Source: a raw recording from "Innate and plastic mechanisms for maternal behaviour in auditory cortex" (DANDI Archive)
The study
Virgin female mice can learn to retrieve isolated pups while co-housed with a mother and litter. The authors imaged excitatory or inhibitory neurons in female auditory cortex during tones, pup calls and altered calls, to ask how much sensitivity to calls is innate and how experience and oxytocin shape it.

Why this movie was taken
It is one of many recordings, not chosen for what it shows and possibly uneventful. NV33 (listed as C57BL/6) was a pup-naive virgin at baseline, before co-housing. Pitch-shifted versions of a pup call were played; the session label suggests call j1a, listed as non-prototypical, with shifts of 3, 6 and 12 (probably semitones). Sound times are not stored. Two-photon imaging in vivo, one grey panel: a calcium indicator (type not stated) in inhibitory neurons brightens as calcium rises with firing. Imaging rate about 3.9 frames/s; the clip covers 0 to 58.62 s, from raw frames 566-799 of 980. Running mean of 5 frames (1.3 s) blurs fast changes; light spatial smoothing; fixed contrast; no motion or bleaching correction. Fine flicker is photon noise. Scale unknown; view may be rotated or mirrored.

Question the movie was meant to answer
Do inhibitory neurons in a naive female's auditory cortex change calcium while pitch-shifted pup calls are played, and if so, which cells and when?

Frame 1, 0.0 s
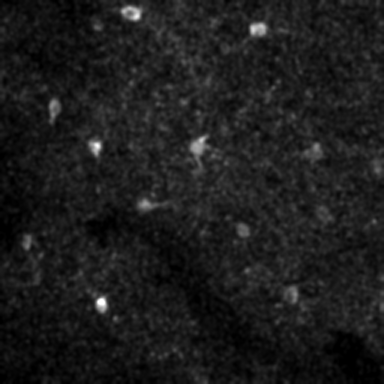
This is a sparse set of inhibitory interneurons in the auditory cortex of a pup-naive virgin female, cells that release GABA to set the gain, timing and tuning of neighbouring excitatory neurons. In auditory cortex generally, sound drives them through thalamic and local excitatory input; their spikes open voltage-gated calcium channels, and the indicator brightens within a fraction of a second, then fades over about a second or more as calcium is bound and pumped out. The experiment asks whether pitch-shifting a pup call changes which of these cells are recruited before any maternal experience.

At this moment about a dozen somata stand out from dim neuropil, scattered as expected for a minority cell class. One cell has a bright cytoplasmic rim around a dark nucleus, the usual sign of indicator kept out of the nucleus. Two central cells show proximal dendrites, one with at least two processes and one with a single tapering process. A small, evenly filled soma is the brightest; it could be firing, expressing heavily or in poor health, and one frame cannot separate resting brightness from activity. The dark oblique band lacking cells is probably a blood vessel or its shadow. Interneuron subtypes cannot be identified here.

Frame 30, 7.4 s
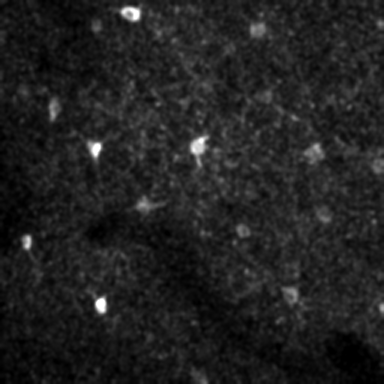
A subset of the interneurons has just been recruited together. Between about 6 and 7.4 s, calcium rises in the two central cells with clear angular or branched somata, the small evenly filled soma, the left-edge cell and, more modestly, the ring-shaped cell. Several of these had dimmed over the first 3 to 5 s, as expected if calcium was being cleared after earlier firing. The small filled soma both fell and recovered, so its brightness is not just fixed expression or poor health.

The cell with the single tapering process and the dim soma beyond the vessel barely change, so the rise is selective. The upper-right cell, bright until about 6 s, dims as the others brighten but keeps its ring outline. Inhibition by other interneurons could silence it, though a small focus shift could contribute, since faint processes appear nearby.

This joint rise is probably not a call response. In other recordings of this mouse and of two other naive females, most large neuropil rises start on a 10.2 s clock counted from the start of the recording, presumably the sound schedule, and 6 to 7.4 s falls just before a tick. Spontaneous or arousal-related shared input is likelier.

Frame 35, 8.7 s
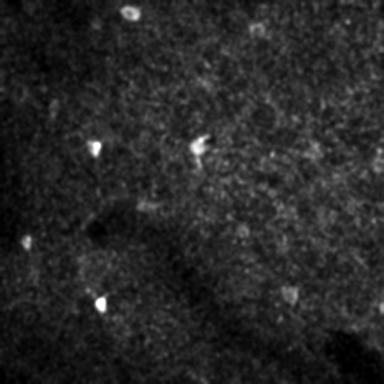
The interneuron processes between the somata have probably begun a sound-triggered calcium rise, while many cell bodies hold or fade. From about 8.2 s the neuropil brightens on both sides of the vessel, reaching roughly 1.7 times its resting level by 8.7 s. That start falls on the 10.2 s clock followed by most large neuropil rises in other recordings of this mouse and of two other naive females, so a scheduled call is the likely trigger, although sound times are not stored. A round dark gap outlined by the brighter neuropil is probably an unlabelled soma, perhaps an excitatory neuron.

The ring-shaped and left-edge cells lose signal, which fits calcium clearance after the earlier joint rise. The cell with the tapering process flattens and some dim somata nearly vanish, partly because the neuropil around them is brighter and partly, perhaps, because the tissue shifts slightly in depth. The upper-right cell stays dim but keeps its ring, so reduced firing remains possible there. The small filled soma and two bright central cells stay bright.

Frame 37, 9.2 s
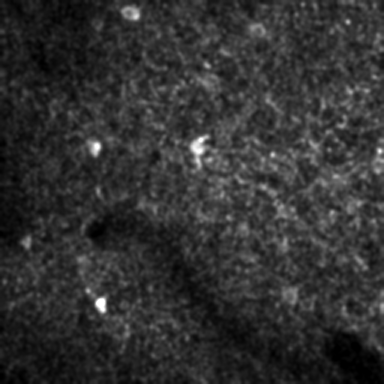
The neuropil calcium rise is building quickly: about 1 s after it began, the signal is roughly 2.2 times its resting level. Dendrites and axons of labelled interneurons that were too dim to see now stand out as separate thin processes around sharper dark gaps, probably unlabelled somata. Displacement alone is unlikely to do this. Another recording of this field, at a depth with more processes in view, has neuropil only about a fifth brighter at rest. In visual cortex too, neuropil pools axonal and dendritic activity and responds to stimuli more reliably than nearby somata (PMC5519560).

A small depth shift probably accompanies it. The flattened cell beside the vessel is almost gone, the star-shaped cell breaks into branching processes, and the left-edge cell drops by about half. The multi-process cell, ring-shaped cell and small filled soma keep their outlines. A call could cause both the calcium rise and the shift, since tones can trigger brief whole-body twitches with pupil dilation in mice (PMC13326863). Direct auditory drive and sound-evoked movement or arousal therefore cannot be separated.

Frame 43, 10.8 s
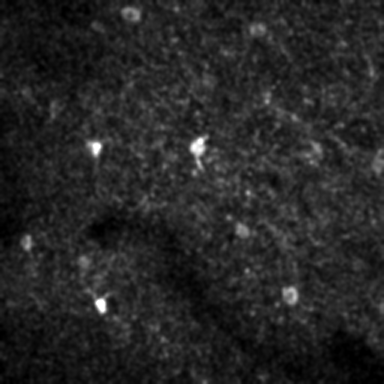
The interneuron processes are now clearing the calcium they gained. The neuropil signal peaks near 9.7 s at about 2.5 times its resting level and loses half of that rise within about 0.8 s, as expected after a brief volley of shared input. From 10.0 to 10.8 s the thin dendrites or axons beyond the multi-process cell fade, and dim somata stand out again on the far side of the vessel.

One of them, the ring-shaped soma farther along the vessel, does more than return. Its rim becomes clearly brighter than before the neuropil rise, around a still-dark nucleus, so it may itself be firing late in the response. The left-edge cell recovers, probably with help from a small depth shift reversing. The multi-process cell and the other bright central soma stay strong throughout. The upper ring-shaped cell keeps its outline while dimming steadily from its peak before the response, which fits continued calcium clearance.

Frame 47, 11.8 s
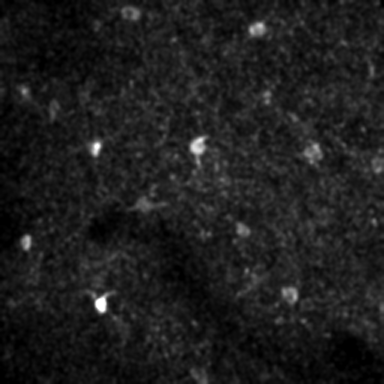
The neuropil response is ending: calcium in the fine processes is almost back to rest about 2 s after its peak. As the background dims, the flattened cell beside the vessel regains a soma with processes on two sides and a partial arc beyond the multi-process cell fills out into a rounded body. Since these outlines change, a small depth shift is probably reversing at the same time. The dim soma near the small filled cell disappears and the other bright central soma loses its thin process.

The upper-right cell brightens, mostly after 11.3 s. It remained a recognisable ring while dim, so a real calcium rise is more plausible than refocusing, and its earlier dimming may have been a true drop in firing; inhibition remains one possible cause. The ring-shaped soma farther along the vessel begins to fade. The small filled soma stays bright, with two short dendrites now clearer, and shows no separable response.

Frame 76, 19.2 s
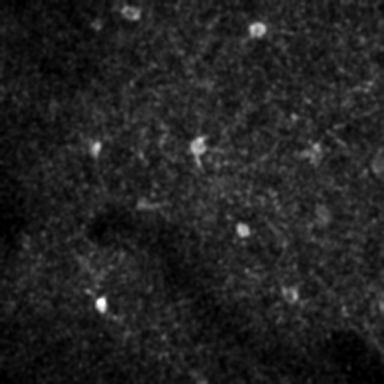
Individual interneurons now appear to change calcium separately between two neuropil rises. The upper-right cell brightens sharply by about 13.1 s, nearly 5 s after the neuropil response began, then declines unevenly, with partial recoveries near 16 and 18.4 s, to a rim around a dark nucleus. Its outline holds while both bright central somata dim, making a burst of firing plausible. The slow, uneven fall could mean continued spiking as well as calcium clearance.

A compact soma across the vessel follows, rising from about 14.3 s to a peak near 16.6 to 17 s and staying brighter than before. This may be firing too, but the flattened cell vanishes and the small filled soma dims at 16.6 s, so displacement probably contributes.

From about 18.4 s the neuropil brightens again, one 10.2 s cycle after its rise at 8.2 s, and fine processes and a faint soma beyond the vessel emerge by 19.2 s. A second scheduled call is the likely trigger, and the central somata begin to brighten with it.

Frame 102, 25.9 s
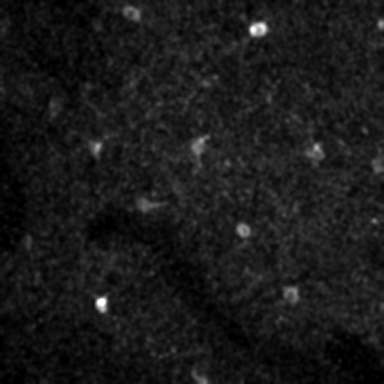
A second scheduled sound has probably driven the interneuron processes, with at least the central somata joining in. Neuropil peaks near 19.7 s at about 1.5 times rest, weaker than the first response, and clears over the next second or two. The two bright central somata peak together at about 20.2 s and fade from 21.5 s, a calcium rise and clearance that follow the neuropil closely. Fine processes vanish and other somata emerge as it fades, so a small depth shift may add to these changes.

The upper-right interneuron does the opposite. It dims at 20.2 s, brightens by 22.5 s and stays high to 25.9 s with its outline unchanged. The flattened cell beside the vessel also keeps a steady soma and process from 22.5 s, which makes a continuing focus change a weaker explanation. Calcium held for over 3 s suggests repeated spiking. The same order, dim during the neuropil rise and bright a few seconds later, followed the first response, so suppression and later release is possible. A star-shaped cell beyond the central somata brightens briefly around 22.5 s, though refocusing could explain that.

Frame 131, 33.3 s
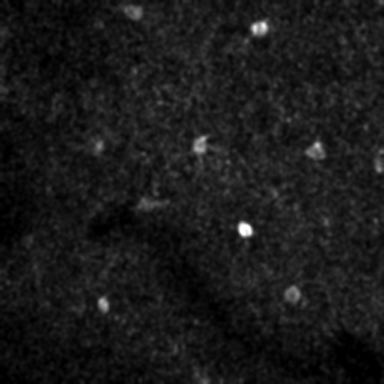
The compact interneuron across the vessel probably fires strongly here, in the clearest somatic calcium rise so far. It is a dim ring around its nucleus through 29.7 s, starts to rise by 30.7 s, is very bright at 32.0 s and stays so at 33.3 s. The earlier plane already cut through its nucleus, so a small depth shift alone would hardly brighten the whole soma this much. Displacement still contributes elsewhere: the flattened cell vanishes at 32.0 s and partly returns at 33.3 s, while the small filled soma dims. The same combination occurred at 16.6 s, so movement or arousal may drive this neuron, as in some cortical interneurons in other work; two coincidences cannot establish that.

The next sound is expected near 28.7 s on the 10.2 s cycle. The neuropil response is very small, only about 10% at 29.7 s, but the angular central soma brightens clearly and peaks then, and the left-edge cell rises slightly later. The upper-right cell again dims as this happens, its plateau ending near 28 s, and partly recovers by 33.3 s. The weak response could reflect a different pitch shift, or a change in the animal's state.

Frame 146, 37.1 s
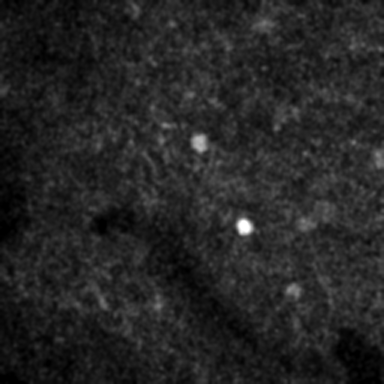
The compact interneuron across the vessel probably fires in a second burst here. Its calcium first clears: between 33.3 and 34.6 s it dims to a rim around its nucleus while the central somata and upper-right cell keep their outlines, so this fall is unlikely to be displacement. By 35.3 s it is very bright again, with a short process visible, and it stays so to 36.3 s before weakening slightly by 37.1 s.

That rise coincides with a real movement of the cortex, which also slides sideways by up to about a quarter of a soma width. From 35.3 s the angular central soma and flattened cell disappear, and the upper-right cell then fades to a smear. The multi-process cell loses its dendrites and becomes a rounded, filled body, as if cut nearer its cap, so its brief peak near 35.8 s is ambiguous. Neuropil brightness hardly changes until after 36 s, showing that displacement by itself need not light up the fine processes. By 37.1 s they do brighten, off the 10.2 s cycle. The burst begins more than 6 s after the last expected sound, so movement or arousal is a likelier driver than a call.

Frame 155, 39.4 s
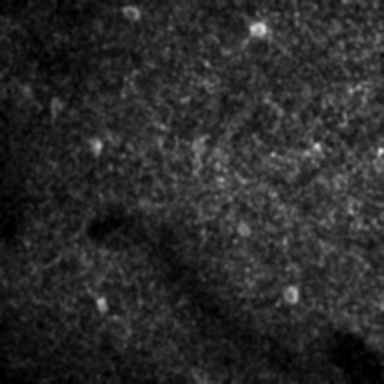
The compact interneuron across the vessel is ending its burst, and its calcium is probably being bound and pumped out. Its soma dims between 37.1 and 37.9 s, while the multi-process cell still looks rounded and filled, so the first part of the fall fits clearance. By 38.4 s it is a rim around its nucleus and by 39.4 s it is faint, but the cortex is now shifting back in depth: the multi-process cell turns irregular, and the angular central soma and small filled soma return.

Neuropil rises twice here. The first rise peaks near 37.6 s at about 1.7 times rest, during the movement and off the 10.2 s cycle, so movement or arousal probably drives it. It falls by 38.9 s, then a new rise starts, close to the next expected sound, and doubles the resting signal by 39.4 s while several somata hold their outlines. A call is the likely trigger of that second rise.

A ring-shaped soma farther along the vessel brightens to between 38.4 and 38.9 s and then dims, through firing or refocusing. The upper-right cell regains its rim and processes and keeps brightening to 39.4 s, which the returning plane could also explain.

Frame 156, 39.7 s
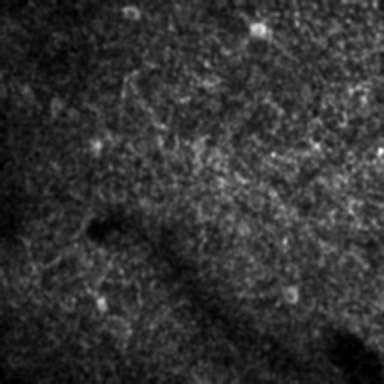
The interneuron processes are gaining calcium rapidly, less than 1 s after the expected start of a sound. Neuropil reaches about 2.4 times its resting level and brightens on both sides of the vessel. Thin dendrites or axons emerge across the tissue, including a branching one among the central somata and others around the small filled soma. Shared input explains such a widespread rise better than displacement: the movement near 36 s changed the somata with little effect on the neuropil, and processes too dim to see at rest can appear when calcium enters them.

The plane is probably not completely steady. A tapering soma near the left edge loses its outline, and the compact soma across the vessel almost merges into its surroundings, partly because the background is brighter. The ring-shaped soma farther along the vessel dims after its earlier peak.

The upper-right cell stays bright with its processes visible, so continued firing is possible, but it shows no clear new rise. The small filled soma also persists. A sound-evoked twitch could contribute to the drive.

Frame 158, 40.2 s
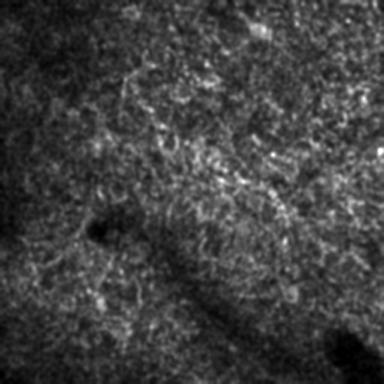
The neuropil response reaches its peak, at about three times the resting level, roughly 1.3 s after its start. Many dendrites and axons of the labelled interneurons are probably active together, and their bright, beaded paths sharpen on both sides of the vessel in nearly the same pattern as at 9.7 s. That repeat shows that much the same set of processes has been recruited again. The 1.3 s averaging would make a sharper onset look this gradual.

Some displacement accompanies it. The upper-right cell changes into an oblique smear, the ring-shaped soma farther along the vessel loses its dark nucleus, and the small filled soma fades and narrows; calcium clearance would dim these cells without reshaping them. A call that startles the mouse could produce both the movement and part of the calcium rise.

Among the central cells, labelled processes now outline a round dark gap, probably an unlabelled neuron. In cortex generally, some interneurons wrap excitatory cell bodies with inhibitory terminals, but these could equally be passing dendrites. The upper-right cell's reshaping leaves no evidence that its firing continues.

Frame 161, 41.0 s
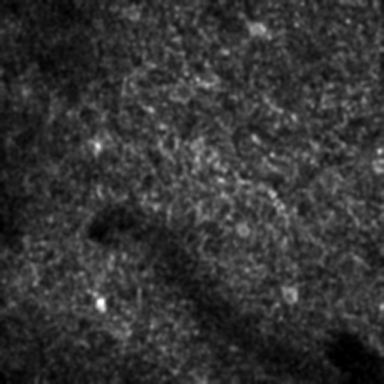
The interneuron processes are clearing their calcium after the peak of the response. From 40.2 to 41.0 s the neuropil rise loses more than a third of its strength, and fine processes fade on both sides of the vessel. The beaded segments keep their layout while dimming, as expected when calcium falls in structures that stay in view.

The imaged plane also seems to be settling back. The small filled soma brightens and sharpens, the ring-shaped soma farther along the vessel regains its dark nucleus, the upper-right cell becomes rounder, and a small ring emerges at the far edge. These outlines cannot be restored by calcium clearance, so the small filled soma's gain is not secure evidence of firing.

The compact soma across the vessel returns only as a faint disk, far below its earlier bursts. It therefore shows no burst with this strong neuropil response, which supports real firing in the earlier ones and suggests that it is not simply driven by whatever activates the neuropil.

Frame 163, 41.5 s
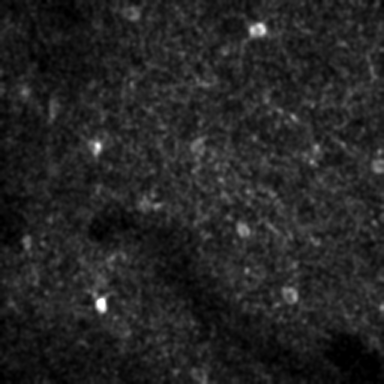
The neuropil response is largely over, as calcium is cleared from the dendrites and axons. The signal dims across the tissue, most quickly between 41.2 and 41.5 s, to about 1.4 times rest. This fast, shared decline resembles the one near 10 to 11 s, which again points to a brief volley of input.

The plane also finishes most of its small displacement. The upper-right cell changes from a smear to a compact bright rim around its nucleus, the small filled soma sharpens with short dendrites, and the flattened cell beside the vessel and a soma near the left edge re-emerge. The beaded segments near the compact soma break up as a thin straight process appears nearby, so refocusing adds to their fading.

The upper-right cell brightens more than most, so firing may add to its return. The compact soma also gains signal, modestly and below its earlier bursts, while the ring-shaped soma farther along the vessel barely changes. Neither gain can be separated from refocusing.

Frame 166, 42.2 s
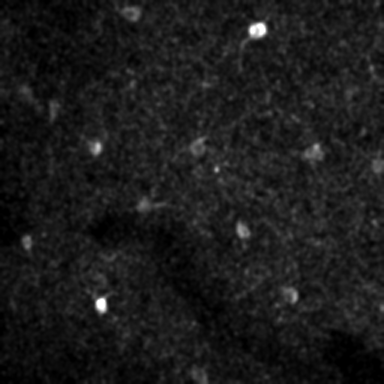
The upper-right interneuron probably fires here, just as the neuropil response finishes. Its rim brightens steadily around a still-visible nucleus, with little change in outline, about 3 s after the expected sound. It also brightened a few seconds after the responses that began near 8 and 18 s, so it may follow the sound with a delay, perhaps on release from inhibition; three cases make this only a candidate. Its curved process becomes clearer, which either calcium entry or refocusing could produce. The angular central soma dims slightly and the small filled soma holds, so any recruitment is selective.

Diffuse neuropil calcium returns to rest, and the beaded segments and the thin straight process beside the compact soma fade. Some displacement continues: the star-shaped cell fills in from two separate spots to an irregular soma, the flattened cell extends a straighter process, and the multi-process cell shows a clearer rim and hooked dendrite. Falling background would make these cells easier to see but would not assemble all of their outlines. A bright spot appears near the multi-process cell by 42.0 s, probably a process cut in cross-section.

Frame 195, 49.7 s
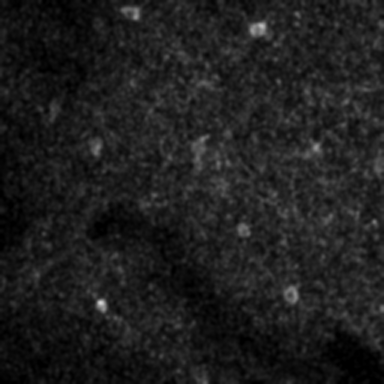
Several interneurons probably stop firing or slow down here, and their calcium is cleared. The upper-right cell stays very bright to 43.5 s, dims by 46.1 s and then holds as a rim around its nucleus. It keeps its rounded outline throughout, which supports the 42.2 s reading of real firing. The small filled soma also fades after 43.5 s, while the ring-shaped soma farther along the vessel persists, so the loss is not uniform.

Some displacement overlaps that fall: the bright spot beside the multi-process cell vanishes by 44.8 s, and the flattened cell fades, then returns by 47.1 s. Thin processes near the compact soma appear and change between 46 and 48.4 s. The compact soma dims by 43.5 s and then stays a weak ring, showing no new burst.

From about 49.2 s the neuropil brightens again, at the next step of the 10.2 s cycle, reaching about 1.25 times rest by 49.7 s. A further call response is probably starting in the interneuron processes. The flattened cell and left-edge soma disappear and the star-shaped cell shrinks to a small bright core, so a slight depth shift accompanies it.

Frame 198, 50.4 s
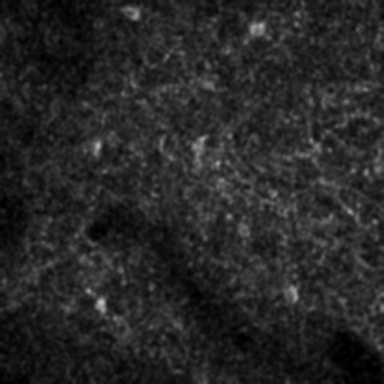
The interneuron processes have reached the peak of another neuropil calcium response, at about 1.6 times rest, roughly 1.3 s after it began. This is far weaker than the one at 40.2 s and close to the one at 19.7 s. It keeps the 10.2 s spacing, so a scheduled sound remains the likely trigger, while the different sizes could reflect pitch shift, adaptation or the animal's state.

Fine processes emerge on both sides of the vessel, including beaded segments flanking the small filled soma, and a long thin process sharpens beyond the star-shaped cell. That cell's core gives way to branching processes, the ring-shaped soma farther along the vessel narrows and loses its clear nucleus, and the left-edge soma disappears. Calcium would not reshape somata, so a small depth shift recurs with the response, perhaps because sounds make the mouse twitch.

The compact soma fades into the brighter neuropil. The angular central soma brightens as it narrows, which makes firing uncertain. The upper-right cell dims modestly, as it did during the response near 20 s.

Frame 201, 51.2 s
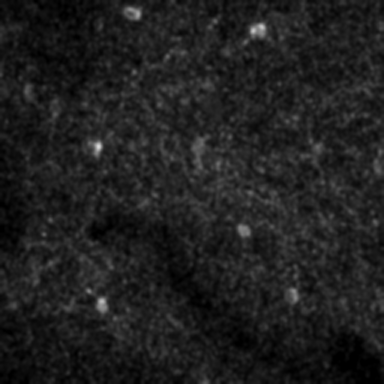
The neuropil response is fading as calcium is cleared from the interneuron processes, falling to about 1.2 times rest by 51.2 s. The star-shaped cell's branches and the long thin process beyond it fade between 50.7 and 51.2 s. The left-edge soma reappears and the upper ring-shaped cell regains a continuous rim, so the small depth shift that accompanied the response is probably reversing too.

Somata begin to brighten as the neuropil dims. The upper-right cell gains signal from its low point near 50.5 s, which repeats its earlier pattern of dimming with the neuropil and recovering afterwards. The angular central soma brightens slightly and widens, through calcium or refocusing.

The compact interneuron across the vessel gains signal steadily, from a faint patch to an evenly filled disk. A similar but fainter disk appeared during the 41.0 s decline, so lower background and refocusing explain at least part of this, though a small calcium rise is possible. The multi-process cell dims while keeping its general outline, through clearance or displacement. The small filled soma persists with little change.

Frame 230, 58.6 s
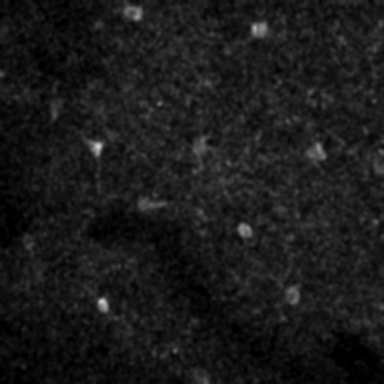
The compact interneuron across the vessel probably fires a strong burst, one of the clearest in the clip. It holds steady to 52.5 s, is very bright by 53.8 s, loses half of that signal by 55.3 s, and shows a small shoulder near 56.8 s before only a modest rim remains at 58.6 s. A dark nucleus re-emerges by 54.8 s. Its outline barely changes, which favours calcium over refocusing. The ring-shaped soma farther along the vessel brightens by about half alongside it and then fades, so shared input is possible.

The upper-right cell comes first. It peaks near 52.7 s, about 3.5 s after the last neuropil response began, and fades by 54.8 s while the compact cell is bright. This delayed rise resembles those near 13, 22 and 42 s.

The cortex shifts in depth near the compact cell's peak: the small filled soma dims and two left-side somata fade. This renews its possible link to movement or arousal, since its bursts do not keep a fixed delay from the 10.2 s cycle. By 58.6 s the flattened cell and the central soma farther from the compact cell regain processes, so their gains are ambiguous.

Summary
Inhibitory interneurons release GABA to shape when and how strongly neighbouring auditory neurons fire. Their own spikes admit calcium, which brightens the indicator and fades as calcium is cleared. The main event here is a repeated calcium rise in the neuropil, the fine dendrites and axons of these labelled cells. It starts near 8.2, 18.4, 28.7, 38.9 and 49.2 s, every 10.2 s, peaks 1 to 1.5 s later and loses half its rise in about another second. Its peaks are about 2.5, 1.5, 1.1, 3.1 and 1.6 times rest. The cortex also shifts slightly in depth during several of these rises, which distorts some somata.

Single somata behave differently. The upper-right interneuron dims during several neuropil rises and is bright a few seconds after most of them, near 13, 22.5, 42 and 52.7 s. The compact interneuron across the vessel bursts near 32, 35.3 and 53.8 s, with a weaker candidate near 16.6 s. Around 35 to 38 s the cortex clearly moves, and an extra neuropil rise peaks off the cycle at 37.6 s.

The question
The movie probably shows that inhibitory neurons in this naive female respond during call playback, mainly in their processes. Sound times are missing, but most large neuropil rises start on the same 40-frame clock, counted from the start of the recording, in two other recordings of this mouse and two of other naive females. A scheduled sound is the simplest trigger. Depth change alone does not explain the rises: the same field imaged at a depth richer in processes is only about a fifth brighter at rest, and the neuropil hardly changed during the clear displacement at 36 s. Direct hearing cannot be separated from sound-evoked movement or arousal, since tones can trigger twitches in mice (PMC13326863).

Among somata, the angular central cell brightens with the rises near 20.2 and 29.7 s, the multi-process cell near 20.2 s, and the upper-right cell follows later; five cycles make these candidates only. The effect of pitch shift is not answered, because the order of the sounds is unknown.

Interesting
1. The neuropil response varies from about 10% to threefold between cycles. Pitch preference, adaptation or arousal could cause this. Confidence that the rises follow the playback schedule is high; confidence in the cause of their size is low. Test with the stimulus log, many repeats per pitch and pupil and motion records.

2. The upper-right cell falls and then rises 3 to 5 s after the neuropil rise begins. It could be inhibited by other interneurons and then released, or be driven by slow arousal. Confidence is low to moderate; the recurring depth shift is a rival for the dips. Test with sound-aligned averages, a calcium-independent reference signal and subtype labels.

3. The compact cell's bursts often accompany depth shifts but keep no fixed delay from the cycle, and the strongest neuropil response, at 40.2 s, brought none. It may follow movement or arousal, as some cortical interneurons do in other work. Confidence is low to moderate. Test with running, whisking and pupil records.

